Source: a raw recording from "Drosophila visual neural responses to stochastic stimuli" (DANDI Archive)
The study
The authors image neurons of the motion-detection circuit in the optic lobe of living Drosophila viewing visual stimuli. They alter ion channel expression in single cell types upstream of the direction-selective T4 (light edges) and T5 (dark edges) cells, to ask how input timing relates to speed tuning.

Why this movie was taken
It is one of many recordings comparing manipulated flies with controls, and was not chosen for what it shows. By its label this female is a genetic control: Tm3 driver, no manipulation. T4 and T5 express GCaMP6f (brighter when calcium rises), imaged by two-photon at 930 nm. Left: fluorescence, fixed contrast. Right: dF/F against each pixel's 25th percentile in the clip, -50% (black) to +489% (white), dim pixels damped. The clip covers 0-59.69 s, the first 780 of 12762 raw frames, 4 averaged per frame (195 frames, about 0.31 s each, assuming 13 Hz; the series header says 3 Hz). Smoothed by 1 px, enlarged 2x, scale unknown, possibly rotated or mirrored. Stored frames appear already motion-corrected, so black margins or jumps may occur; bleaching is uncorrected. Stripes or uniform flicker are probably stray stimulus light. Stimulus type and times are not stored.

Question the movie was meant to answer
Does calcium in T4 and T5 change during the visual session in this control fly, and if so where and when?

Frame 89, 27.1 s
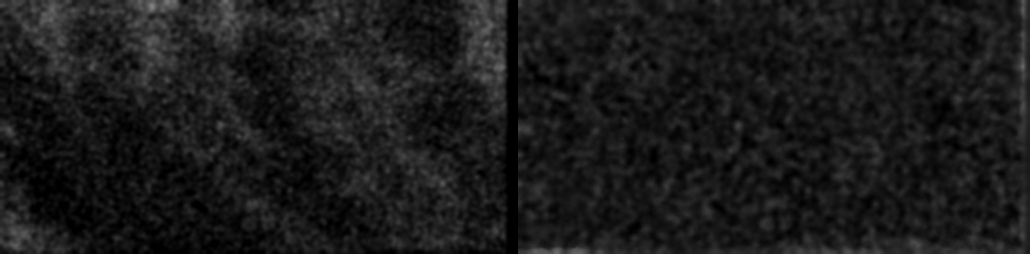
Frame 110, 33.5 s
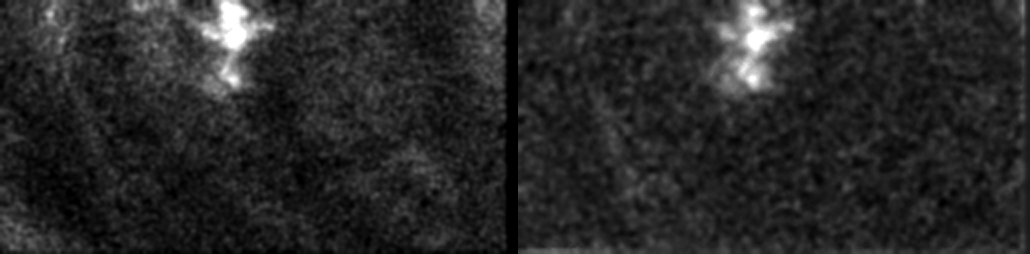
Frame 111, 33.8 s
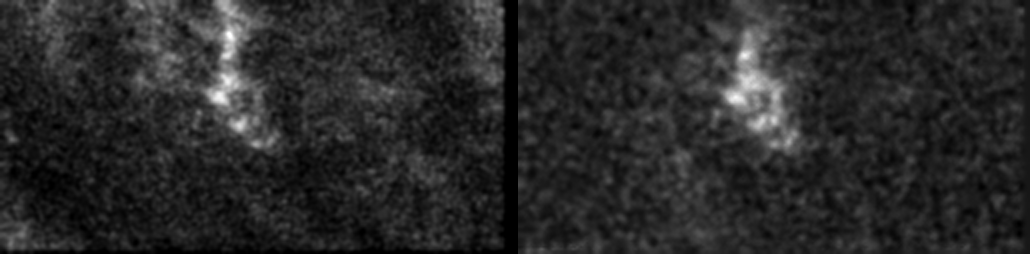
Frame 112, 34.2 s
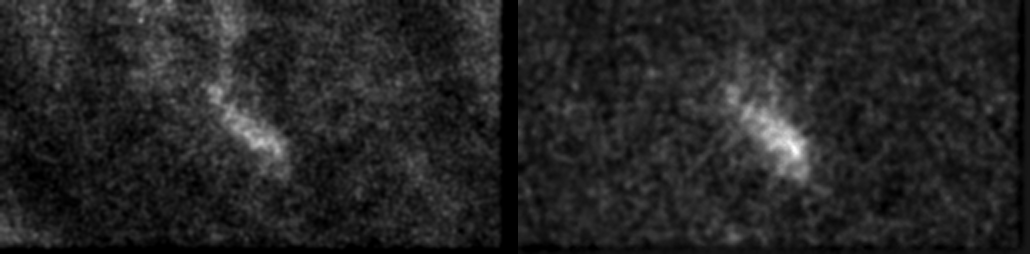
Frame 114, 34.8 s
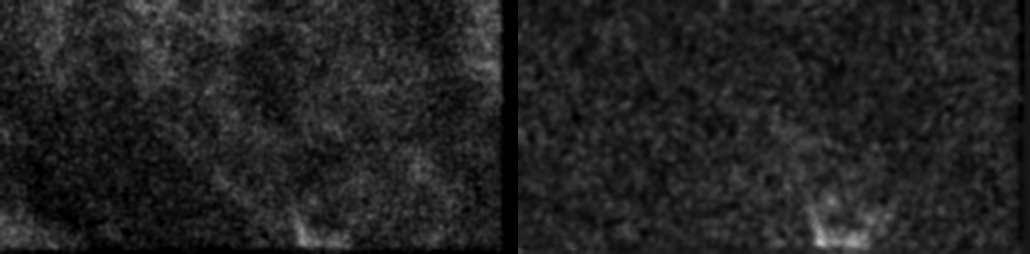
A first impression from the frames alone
A distant T4/T5 patch responds late and slowly in both darkening episodes, at nearly the same delay although the waves ran in opposite directions. Seen: the patch brightens over about 24-27 s (clear at 25.5 s, after wave 2) and faintly over 48.6-49.8 s (seen at 49.2 s, after wave 4), but not after the strong waves 1 and 3. A faint signal near the bend accompanies it both times. Inference: if edges sweep every 12 s at one speed and then reverse, a retinotopic site reached late in one direction should be reached early in the other, and the two latencies should sum to the same value at every site. With frames measured from an arbitrary common start, the band gives about 11.4 s (wave 1) and 34.0-24 = 10 s (wave 3), a sum near 21.4 s. The patch gives about 25.5-12 = 13.5 s and 49.2-36 = 13.2 s, near 26.7 s. An excess of about 5 s does not fit a simple sweep. A slow response of these cells to darkening or to the end of the sweep, slow input from another neurite type, or a focus change that accompanies each episode would fit better.

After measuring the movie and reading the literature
A fly motion-circuit patch responds late to darkening
In this fly, one patch of motion-detecting neurons brightened late in both dark sweeps shown, although the dark edge travelled in opposite directions, and similar late sites appeared in two of five other flies; the cause is not known.

The cause could not be tested: the clip has one trial per direction, no stimulus times and no full-field dimming. What follows separates what is seen from what is inferred.

T4 and T5 cells signal moving light and dark edges. Stray display light gives the sequence: brighten, darken, then both again with the opposite profile, 12 s apart. The terminal bands follow these edges.

The reported patch is real. It brightened in 2 of 2 dark sweeps (peaks 25.2 and 48.9 s, z 13.2 and 7.7) and 0 of 2 light sweeps. Five of six sub-regions answered both dark sweeps. Eight of eight brain movements outside the episodes produced no patch signal, though one movement falls inside the second episode. Averaging four frames cannot make responses lasting 1.2-3.1 s. The companion site at the band's bend is late only after the first darkening.

The reader's timing argument holds by peaks. A site crossed by an edge in both directions should give a constant latency sum: 22 of 22 light-responding blocks here give about 21.5 s, the patch 26.1 s. By onset the excess is only about 2.5 s, because the first response starts with the band and then persists. 'Slow and late-peaking' is more accurate than 'late'.

Across six flies, 16 of 134 dark-responding blocks were late in both directions, against 0 of 183 light-responding blocks. They come from three flies: this one, an Mi1 control and a Tm3 control. Only nine are dark-only, none of them in the Tm3 control. Another Tm3 control and an Mi4-CacRNAi fly had none, and one fly barely responded. Neighbouring blocks are not independent, and the cut-off was chosen after seeing the data.

What drives it is inferred. Relative dimming is steepest near the end of a dark sweep in either direction. Here that is 24.6 and 48.3 s, with patch peaks 0.6 s later each time. Late blocks fit log dimming better than linear in 16 of 16 cases, but a late template favours late blocks by construction. Several results go against it: in the two other flies the late sites peak about 3 s before their own clocks' steepest log fall, early ON counterparts are few, and one clock gives a non-causal lag. A slow local dark response remains a serious rival, since the bend site also persists.

The nearest known result is the sustained, dark-weighted OFF signal in the T5 input Tm9, with L3 upstream. What may be new is its appearance in T4/T5-labelled tissue independent of edge direction. The source paper could not be opened.

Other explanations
1. Slow or sustained local dark-edge response (about 30%). For: onset with the band in the first sweep, 3 s plateau, onset-sum excess only about 2.5 s; the bend site on the band also stays above z 3 until 26.5 s. Against: the second response starts about 2 s after the band's dark wave and has no early part above z 3.5.
2. Two populations with different receptive fields in one region (about 15%). For: first-sweep centroid drifts from y 59 to 47. Against: 5 of 6 sub-regions and 6 single blocks answer late in both sweeps. Blocks may still mix cells.
3. Vertical-tuned cells answering display borders or a reflection (about 10%). The late site in rec_15983291 stays in one place. Not testable without the stimulus geometry.
4. Focus or motion artefact (about 3%). 8 of 8 movements outside the episodes give no patch signal; a rare z shift is not excluded for the second episode.
5. Processing or noise (about 2%). Four-frame averaging (0.31 s) cannot create 1.2-3.1 s responses. The signal is in the fluorescence panel, so the dF/F baseline did not make it. Stray-light over-subtraction would last through the dark period, but the patch is back at baseline by about 27 and 50.2 s. A single optical plane can hide which layer or cell type it is, and the excerpt holds only one trial per direction.

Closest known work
- PMC8371135 (opened), nearest: Tm9, a T5 input, gives sustained responses to full-field OFF flashes, stronger for gray-to-dark. Same: slow, dark-weighted OFF drive toward T5. Different: input neurons and flashes. Left as new: a late calcium signal in T4/T5-labelled tissue in both directions of a dark edge.
- PMC8967382 (opened): L3 gives sustained OFF signals and amplifies the darkest luminances. Different: lamina neurons, no reversed-edge test.
- PMC5582866 (opened): T4/T5 terminals have direction selectivity about 0.8, also for edges. Late responses not seen in the passages read.
- PMC6917495 (opened): T5 recordings show fast depolarization and persistent offset hyperpolarization; no seconds-long late depolarization in the passages read.

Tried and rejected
- Motion artefact: margins, registration quality and ten movements; not supported.
- First registration failed on a software argument, redone. One plotting script failed midway, redone.
- At 6-px blocks and z>4.5, no dark-only block passed in this movie, and only one block passed z>4 in both dark sweeps. The six late blocks appear at 12-px averaging.
- Log versus linear dimming: lag differs between clocks, sometimes non-causal, and the log preference is partly built in.
- 'Late' cut-off of 12.4 s was chosen after seeing the latencies; the same cut-off on light sweeps gives 0 of 183.

